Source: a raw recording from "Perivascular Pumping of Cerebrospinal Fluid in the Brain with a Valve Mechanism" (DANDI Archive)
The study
The authors imaged penetrating branches of the middle cerebral artery by two-photon microscopy in living mice, at two depths (0 and 100 µm), and puffed air on the whiskers to study functional hyperemia, the blood-flow response to neural activity. They ask how arterial wall motion could pump cerebrospinal fluid along the spaces around these vessels.

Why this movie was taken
It is one of many recordings in the collection, not chosen for what it shows, so it may be uneventful. Male C57BL/6JRj mouse 305, 99 days old, recording 4. Depth is 100 µm by session name; the file's stock text says 0 µm. One grayscale panel: FITC dye in the blood makes vessel lumens bright, so their width reports diameter; vessel wall and cerebrospinal fluid are not labelled. The round profile near the centre is the penetrating artery in cross-section, with other vessels around it. Baseline 0 to 30 s, air puffs 30 to 60 s (protocol timing), no stimulus 60 to 97 s. Raw rate 59.19 Hz; 33 raw frames are averaged per frame (0.6 s), so heartbeat pulsation is not resolved. Contrast is fixed; motion and bleaching are uncorrected. Comb-like edges are scan artefacts. Scale not recorded; the picture may be rotated or mirrored.

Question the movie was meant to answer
Does the artery's diameter change around whisker stimulation at this depth, and if so, when and how?

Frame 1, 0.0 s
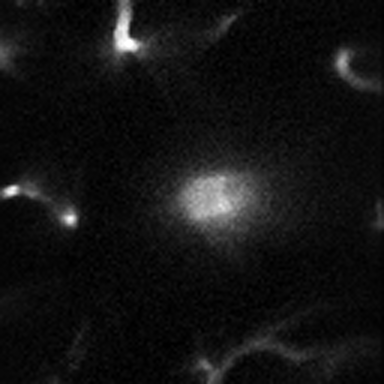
A penetrating branch of the middle cerebral artery dives through the cortex here, carrying blood from the surface to the capillaries that supply the neurons. FITC fills only the plasma, so the round central profile is the artery's lumen. Its endothelium, smooth muscle, the fluid space outside and the astrocyte endfeet are all unlabelled. From other work, smooth muscle holds such arteries partly constricted. When nearby neurons fire, signals from neurons, astrocytes and endothelium relax that muscle, and the artery widens over about a second or more. A moving wall could also displace cerebrospinal fluid around it, which is why the authors puff the whiskers.

The artery is now at rest, 30 s before the first puff, with a slightly oval lumen that serves as the reference diameter. One flank is dimmer than the core, perhaps because the artery runs obliquely through the plane. Its margin fades into a haze, probably out-of-focus dye above and below the plane, so small wall movements will be hard to judge. Thin capillaries bend in and out of the plane, but few come near the artery, matching the capillary-poor sleeve known around cortical arteries. This capillary-rich view, with no broad surface vessels, fits 100 µm better than 0 µm. One frame cannot show whether the resting tone is steady.

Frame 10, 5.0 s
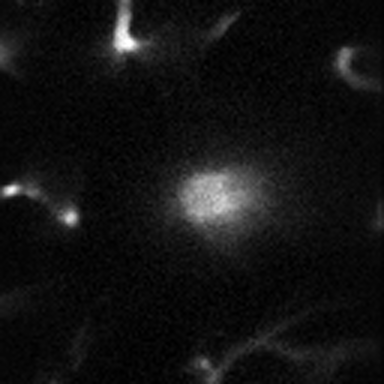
The artery holds its resting tone through these first 5 s of baseline. Its smooth muscle is probably keeping a near-constant partial contraction against blood pressure, since the lumen keeps its size and oval shape, with only edge flicker between moments. The dim flank looks slightly fuller at 5 s, but this is too small and too blurred to call dilation. Slow spontaneous oscillations of tone (vasomotion), known in other cortical arteries at roughly one cycle per 10 s, are not evident, though 5 s is too short to exclude them.

Several capillaries change slightly at the same time: the branched one dims along its arch, while another ends in a broader spot. Capillaries are unlikely to remodel this fast, so the tissue has probably shifted a little through the focal plane, which could also alter the artery's apparent edge.

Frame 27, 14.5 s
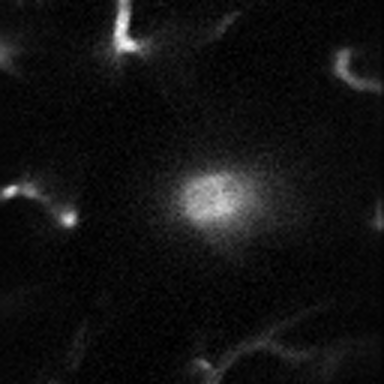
The artery's resting tone wavers slightly between 5 and 14.5 s. The lumen swells by about 2% in mean diameter around 7 to 10 s, mostly along its long axis and toward the dim flank, and returns to its earlier size by about 12 s. Its smooth muscle may have briefly loosened and tightened again, as in spontaneous vasomotion, but the swell is close to the frame-to-frame scatter of about 1%, and a slightly different level through an oblique artery could mimic it. The record now spans about one cycle of typical vasomotion, so a large swing in tone is unlikely while a small one is possible. This sets the size a later response must exceed.

The surrounding capillaries again change together. The hooked one fills out along its tail and the branched one sharpens along its arch, while fainter segments fade and the whole network shifts very slightly. This mixture fits brain tissue moving a little through the focal plane better than capillaries changing calibre or perfusion, and the same movement could contribute to the artery's swell.

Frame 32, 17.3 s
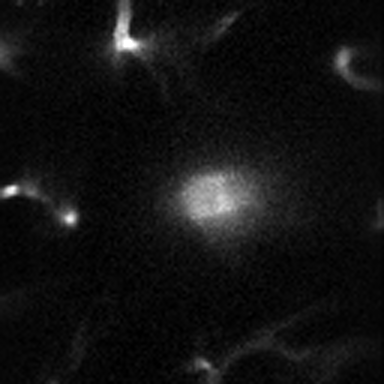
The artery still shows no clear change of tone, now about 13 s before the first puff. Its bright core keeps its width and oval outline, so the smooth muscle is probably holding its contraction. The dim flank is fuller again at 17.3 s, having waxed at 5 s and waned by 14.5 s, but the lumen is no wider overall and the core's sharper opposite edge stays put, so this is not dilation.

The capillaries suggest that the tissue is drifting through the focal plane. By 16.7 to 17.3 s a faint, thin segment emerges near the bend of the brightest capillary, on the side toward the artery, while the hooked capillary loses its tail and the branched one fades along its arch. The new segment is probably part of an existing capillary entering focus. A vessel newly filling with plasma is possible, but would not explain the simultaneous fading elsewhere. The same drift could make an obliquely cut artery's flank brighten without its wall moving.

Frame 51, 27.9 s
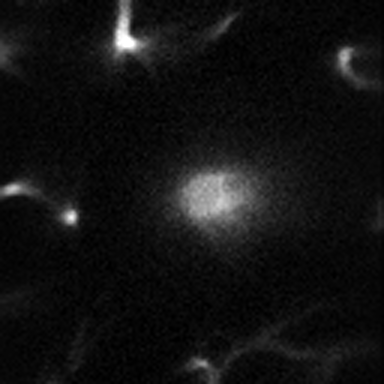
The artery reaches the end of baseline, about 2 s before the first puff, without a clear change of tone. Its bright core keeps nearly the same width from 17.3 to 27.9 s, so the smooth muscle probably stays steadily contracted. Across the whole baseline its mean diameter has varied by only about 2% either way, which makes large vasomotion unlikely here and gives a usable resting reference for the puffs.

One capillary beside the artery does change. From the start until 21.2 s its arch holds a short bright stretch of plasma, a narrow dark gap and a dimmer stretch beyond, all fixed in place; by 21.7 s the two stretches merge into a smooth, continuous lumen, which persists. Blood cells exclude FITC, and flowing cells would blur into an even lumen in 0.6 s averages, so a gap that stays put suggests cells that had lodged there and then moved on. Stalls are recognised in this way in mouse cortex, and most last under about 8 s (PMC10495839), so this one would be long. The other capillaries show no comparable step then, which makes a focus shift less likely. The thin segment near the brightest capillary's bend has nearly faded by 27.9 s, which fits focal drift better than a newly filled vessel.

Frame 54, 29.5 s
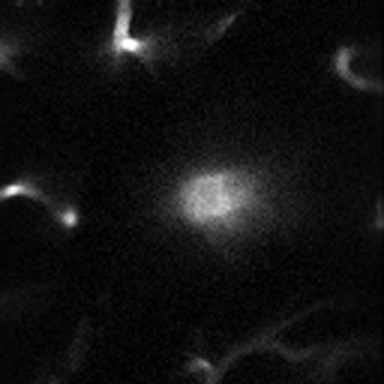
The artery still holds its resting tone as the first puff arrives. Its bright core keeps its width and oval outline from 27.9 to 29.5 s, and both edges stay put, so the smooth muscle has probably not relaxed. The averaging window of this last frame ends at about the nominal puff onset, too early for a dilation that usually takes about a second to develop. It therefore still counts as resting reference, with no sign of dilation starting beforehand.

The capillaries rearrange together, mostly in the last half-second. The hooked one dims at its tip and fills along its tail, the brightest one shifts its peak along the bend, and the arched one brightens while its end spot weakens. Such mixed changes fit a small movement of the tissue through the focal plane, perhaps from breathing or a body movement, better than altered capillary flow. Movement like this could recur during the puffs, so a real dilation should widen the lumen along several axes at once, by more than the resting variation of about 2%, though not necessarily equally on every side.

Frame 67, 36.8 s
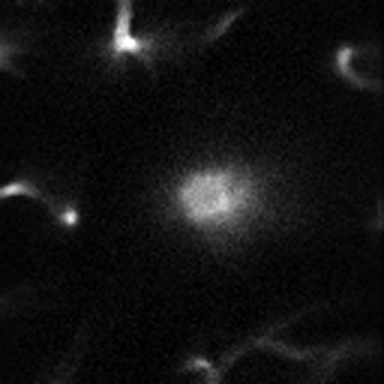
The artery shows no clear dilation nearly 7 s into the nominal puff period, although functional hyperemia usually widens arteries like this within a few seconds. The lumen does fill out briefly around 34 to 35 s, by about 1% in mean diameter over baseline and 2% over the seconds just before, and it is back near its resting size by about 38 s at the latest, since 36.8 s is already close to it. Other arteries in this collection dilate by several times as much at about this delay, so a weak response is possible, but this swell is no larger than the one at rest around 7 s. The smooth muscle has probably not relaxed strongly at this depth. The puffs may have driven neurons supplied by another artery, or the response may be weak; nothing here shows neural activity directly.

The capillaries again change unevenly: the hooked one brightens at its tip as its tail fades, and the branching one below the artery shifts its visible fork. Continued tissue movement through focus explains this better than a change in capillary flow.

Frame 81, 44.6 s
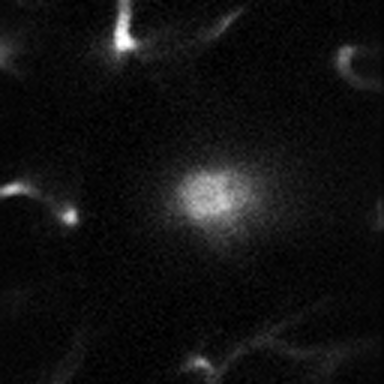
The artery still shows no clear dilation almost 15 s into the nominal puff period, by which time a sustained hyperemic response would usually be well established. Its bright core keeps essentially the same width and outline from 36.8 to 44.6 s, and the sharper edge does not continue the marginal outward shift suspected earlier. The dim flank and the haze below the core vary a little, without opposite edges moving apart. The smooth muscle has therefore probably kept most of its tone here. A brief response to each puff might be blurred by averaging, but a large, lasting relaxation is now unlikely.

The brightest capillary loses part of its side arm at the bend between 39.6 and 41.8 s while its straight limb stays bright. Meanwhile the hooked capillary dims, the short straight one sharpens, and the branching one shows more of its upper limb. Together these changes suggest a small focal shift, rather than a coordinated rise in capillary filling.

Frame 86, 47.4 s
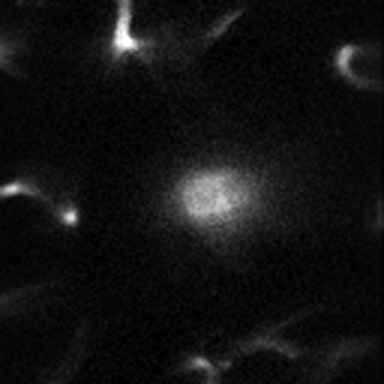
The artery keeps its tone about 17 s into the nominal puff period. The lumen has nearly the same width and outline at 47.4 s as at 44.6 s, and its opposite edges do not separate, so the smooth muscle has probably not relaxed appreciably.

The capillaries change in two ways. From about 45.7 s a faint, thin segment emerges on the far side of the arched capillary and persists, which fits tissue moving a little further through the focal plane. The artery is less affected by such movement, probably because it runs steeply through the plane, so nearby depths have similar cross-sections.

Below the artery, the branching capillary abruptly becomes uneven at 46.8 to 47.4 s: its oblique link toward the small hooked vessel breaks up, while the plasma at its arch brightens. Moving blood cells average out to an even lumen at this frame rate, so bright stretches beside dark gaps suggest that cells and plasma have briefly slowed or stopped in it. A focal shift could also fade the link, but would less easily brighten the adjoining stretch within one frame.

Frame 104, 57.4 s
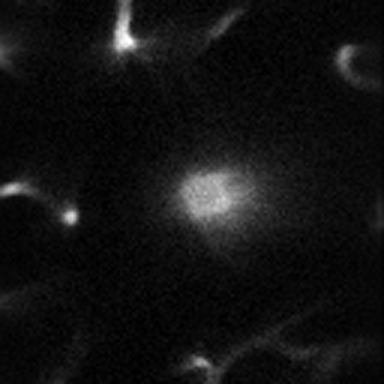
The artery still shows no clear dilation about 27 s into the nominal puff period, so its smooth muscle has probably kept most of its tone through nearly the whole stimulus. The lumen's mean diameter stays at or slightly below its baseline value from 47.4 to 57.4 s. The sharper edge moves outward by about 2% of the diameter around 54 to 57 s, but the lower flank draws in on the opposite side, so the artery is displaced sideways relative to its neighbours rather than widened. The dim flank becomes a little more distinct from the core at times, including at 57.4 s. A sustained hyperemic widening would normally be established by now; a change of one or two percent could still hide in the blur.

Below the artery, the branching capillary is evenly filled again by 48.5 s, including its oblique link to the small hooked vessel, and stays so through 57.4 s. The whole interruption lasted only about one to two seconds. Such a brief, complete recovery fits blood cells pausing and then moving on, although a short movement of the tissue out of focus and back remains possible.

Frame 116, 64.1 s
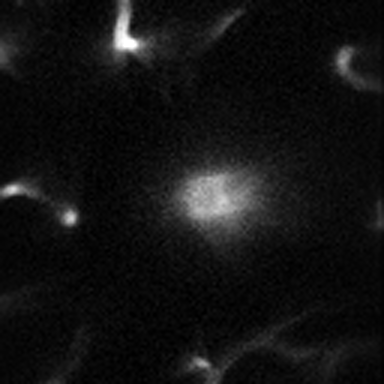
The artery passes the nominal end of the puffs without a large change of tone. If its smooth muscle had relaxed strongly during stimulation, the lumen should begin to narrow within seconds of 60 s, but it does the opposite: between about 61 and 63 s it widens by some 2 to 3% from its slightly narrow puff-period size, along all four measured axes, and is starting to subside at 64.1 s. Some other arteries in this collection also dilate just after the puffs end, so a weak relaxation is possible. At its largest, though, the lumen is no wider than in the small swell at rest around 7 s, so a response is not established.

The artery also swings back toward its dim flank at the same time, reversing its sideways displacement, so the sharper edge moves inward while the flank fills. The brightest capillary regains its side arm at the bend by 64.1 s, while the hooked one fills along its tail and the arched one's end spot weakens. These mixed changes fit displacement of the cortex, which could account for part of the artery's apparent change.

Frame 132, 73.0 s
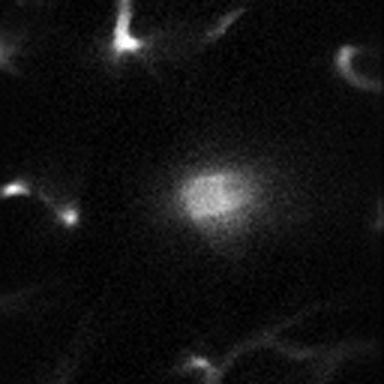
The artery returns to its usual size in the 13 s after the nominal end of the puffs and shows no undershoot. The small fullness at 63 to 65 s is gone by about 66 s, and the lumen then stays within 1 to 2% of its baseline diameter, so its smooth muscle has probably resumed much the same tone. In the last frame the dim flank joins the core in a neater, slightly tilted oval, while the lower margin on that side pulls in. This reshaping without a change of width fits a slightly different level of an obliquely cut artery.

The arched capillary brightens gradually, then at 73.0 s its bright plasma stretch ends abruptly and a dark gap opens before a broader end spot. A blood cell pausing in the lumen would leave such a sharp gap, and this capillary already held a fixed gap until 21.2 s, so it may be prone to brief stalls. The short straight capillary sharpens and the hooked one's tail fills at about the same moment, so some tissue movement also contributes.

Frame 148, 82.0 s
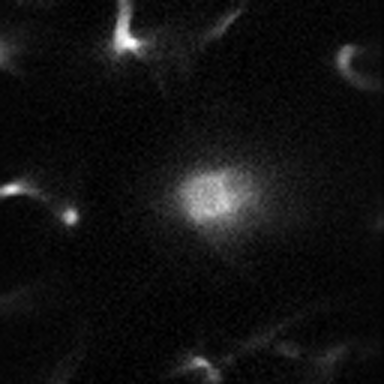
The artery still holds its tone 22 s after the nominal end of the puffs, so a slow recovery constriction now looks unlikely as well. The bright core keeps nearly the same width from 73.0 to 82.0 s, and its sharper edge stays put. The neat tilted oval seen at 73.0 s does not last: by 82.0 s the core is rounder and the dim flank is distinct again. A reshaping that reverses without a change of width supports a shifting level through an oblique artery, rather than smooth muscle relaxing or contracting.

Below the artery, flow in the branching capillary has probably stopped. Until about 79 s it is evenly filled; from 79.7 to 80.3 s its oblique link and lower limb break into alternating plasma stretches and dark gaps that keep nearly the same places through 82.0 s. Moving blood cells would blur into an even lumen, whereas stalled ones leave fixed shadows (PMC10495839). The arched capillary's gap closes by 73.6 s, but its bright plasma ends short again from about 76.4 to 81 s and lengthens at 82.0 s, as if cells paused and moved on. The thin segment beside the brightest capillary's bend appears at 74.7 s and is lost by 75.8 s, which fits slight tissue movement.

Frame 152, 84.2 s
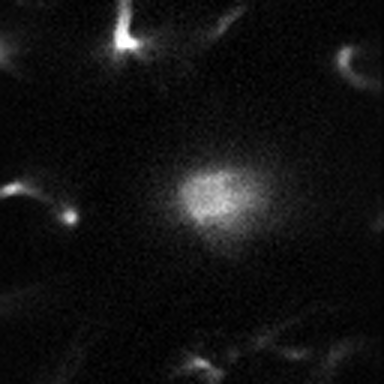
The artery begins to widen, 24 s after the nominal end of the puffs. From 82.5 to 84.2 s its mean diameter rises from its resting value to about 4% above it, twice the largest swell seen at rest and still climbing. The lumen grows along several axes: the dim flank and the lower margin move out most, while the sharper edge hardly moves. Probably its smooth muscle is relaxing. Dilations in other arteries of this collection are also lopsided, with one wall moving several times as far as the wall opposite, so an unmoved edge does not exclude relaxation. A changed level through an obliquely cut artery could mimic it, but the surrounding capillaries show no change in focus that follows this time course. The timing suggests a spontaneous or movement-driven event; in awake mice, small body movements and whisking are common causes (PMC8802326), but behaviour is not recorded here.

The branching capillary below the artery stays broken into bright plasma stretches and dark gaps, so its probable stall continues. The thin segment beside the brightest capillary's bend is faintly visible until 83.1 s, shrinks to a stub at 83.6 s and is almost gone by 84.2 s, a sign of slight tissue movement.

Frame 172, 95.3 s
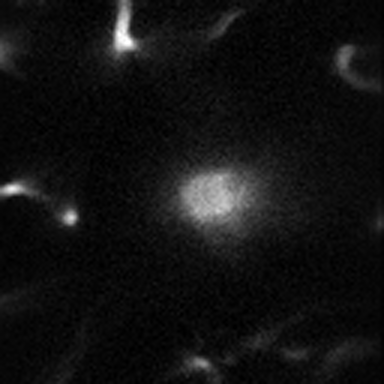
The artery completes a small, transient dilation. Its mean diameter peaks about 6% above baseline at 84.7 s, stays 4 to 5% above it until about 86 s, then falls gradually, returning to within about 1% by 90 s and to baseline by about 92 s. A rise over about 2 s followed by a slower decline matches the larger dilations of other arteries in this collection, so smooth muscle probably relaxed and then recovered its tone. Widening on the dim flank and lower margin dominates while the sharper edge hardly moves, so a shifted level through an oblique artery is not fully excluded. Starting more than 20 s after the nominal end of the puffs, it cannot readily be called a response to them. By 95.3 s the lumen is back to its rounder resting outline.

The branching capillary remains divided into the same plasma stretches and gaps throughout, so its probable stall outlasts the dilation, although stalls are known to become rarer around arterial dilations (PMC10495839). The brightest capillary shows a small dim extension beside its bend at 93.7 s, then loses it and much of its side arm by 95.3 s, which fits slight tissue movement through focus.

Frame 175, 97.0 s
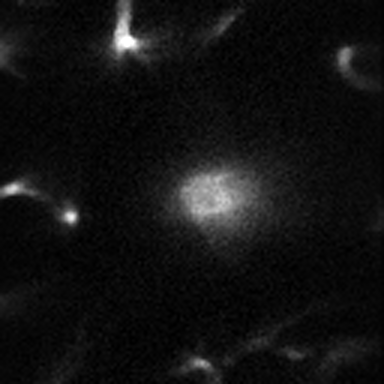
The artery ends the record at its resting tone, 37 s after the nominal end of the puffs. Its mean diameter stays within about 1% of baseline from 95.3 to 97.0 s, and the sharper edge stays put, while the dim flank becomes fuller again and more distinct from the core. After its late transient widening the lumen has neither stayed dilated nor clearly undershot, so the smooth muscle has probably regained its usual contraction.

The branching capillary below the artery still shows the same bright plasma stretches and dark gaps as at 80 s, so if it is stalled, the stall has lasted at least 17 s and outlasts the record. The thin segment beside the brightest capillary's bend reappears faintly at 96.5 s, reaching toward the artery, and shrinks to a short stub by 97.0 s as the bend and side arm brighten. The hooked capillary brightens at its tip while its tail fades. These quick and mixed changes suggest tissue movement through focus.

Overall, no clear diameter change accompanied the puffs; the one widening beyond resting variation came later, after 82 s.

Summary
A penetrating artery feeds deeper cortex, and its smooth muscle tone sets how much blood passes. From other work, nearby neural activity relaxes that muscle within seconds, and the moving wall could displace the surrounding cerebrospinal fluid. FITC-filled plasma shows only the lumen here, so tone is inferred from its width.

The artery kept its mean diameter within about 2% of resting through baseline (0 to 30 s) and reached no more than 1.5% above it in the nominal puff period (30 to 60 s), when it was on average slightly narrower. Small swells around 35 and 63 s were no wider than one at rest around 7 s. The clearest change came late: from 82.5 s the lumen widened, peaked about 6% above baseline at 84.7 s and returned to rest by about 92 s. It grew mainly toward its dim flank and lower margin. Clear dilations in other arteries of this collection can be as lopsided, so this was probably a brief relaxation, though a shifted level through an oblique artery is not fully excluded.

Two capillaries showed signs of interrupted flow. The arched one held a fixed dark gap until 21.2 s and was smooth by 21.7 s; the branching one broke into plasma stretches and gaps briefly at about 47 s, and from 79.7 s to the end. Other capillary changes were mixed and reversible, and probably reflect tissue moving slightly through focus.

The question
The movie answers the question partly. It shows no clear diameter change during whisker stimulation at this depth, so no onset or time course of a puff response can be given. The only widening beyond resting variation began more than 20 s after the nominal end of the puffs, too late to attribute to them; spontaneous or movement-driven dilation is more likely, but behaviour was not recorded. The same kind of measurement finds dilations of about 7 to 17% in several other arteries of this collection, so a response of that size would have been seen. Responses of one or two percent, which the swells at 35 and 63 s might be, and heartbeat pulsation remain unresolved because of the blurred margin, focal movement and 0.6 s averaging. Neither neural activity nor puff delivery is visible, so an ineffective stimulus and a different responding region cannot be separated. Fluid movement was not imaged.

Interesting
1. The artery probably dilates on its own at 82.5 to 92 s, with a fast rise and slower fall. In awake mice, whisking and small body movements commonly drive such events (PMC8802326). Confidence in a widening is fairly high, in smooth muscle relaxation moderate, and in its cause low. Motion-corrected, three-dimensional imaging with monitoring of whiskers, body movement and arousal would test it.

2. The branching capillary holds the same plasma stretches and gaps for at least 17 s, and the arched one for at least 21 s. Stalled blood cells leave such fixed shadows, and most stalls last under about 8 s (PMC10495839), so these would be long. Confidence is moderate, since labelled blood cells and fast line scans are missing. The branching capillary's stall persists through the artery's widening.

3. The artery's lumen has a persistently dimmer flank beside its core (27.9, 97.0 s). An oblique course or a branch leaving nearby is likely; uneven red-cell distribution is possible. Confidence is moderate for geometry. A z-stack and labelled red cells would test this.

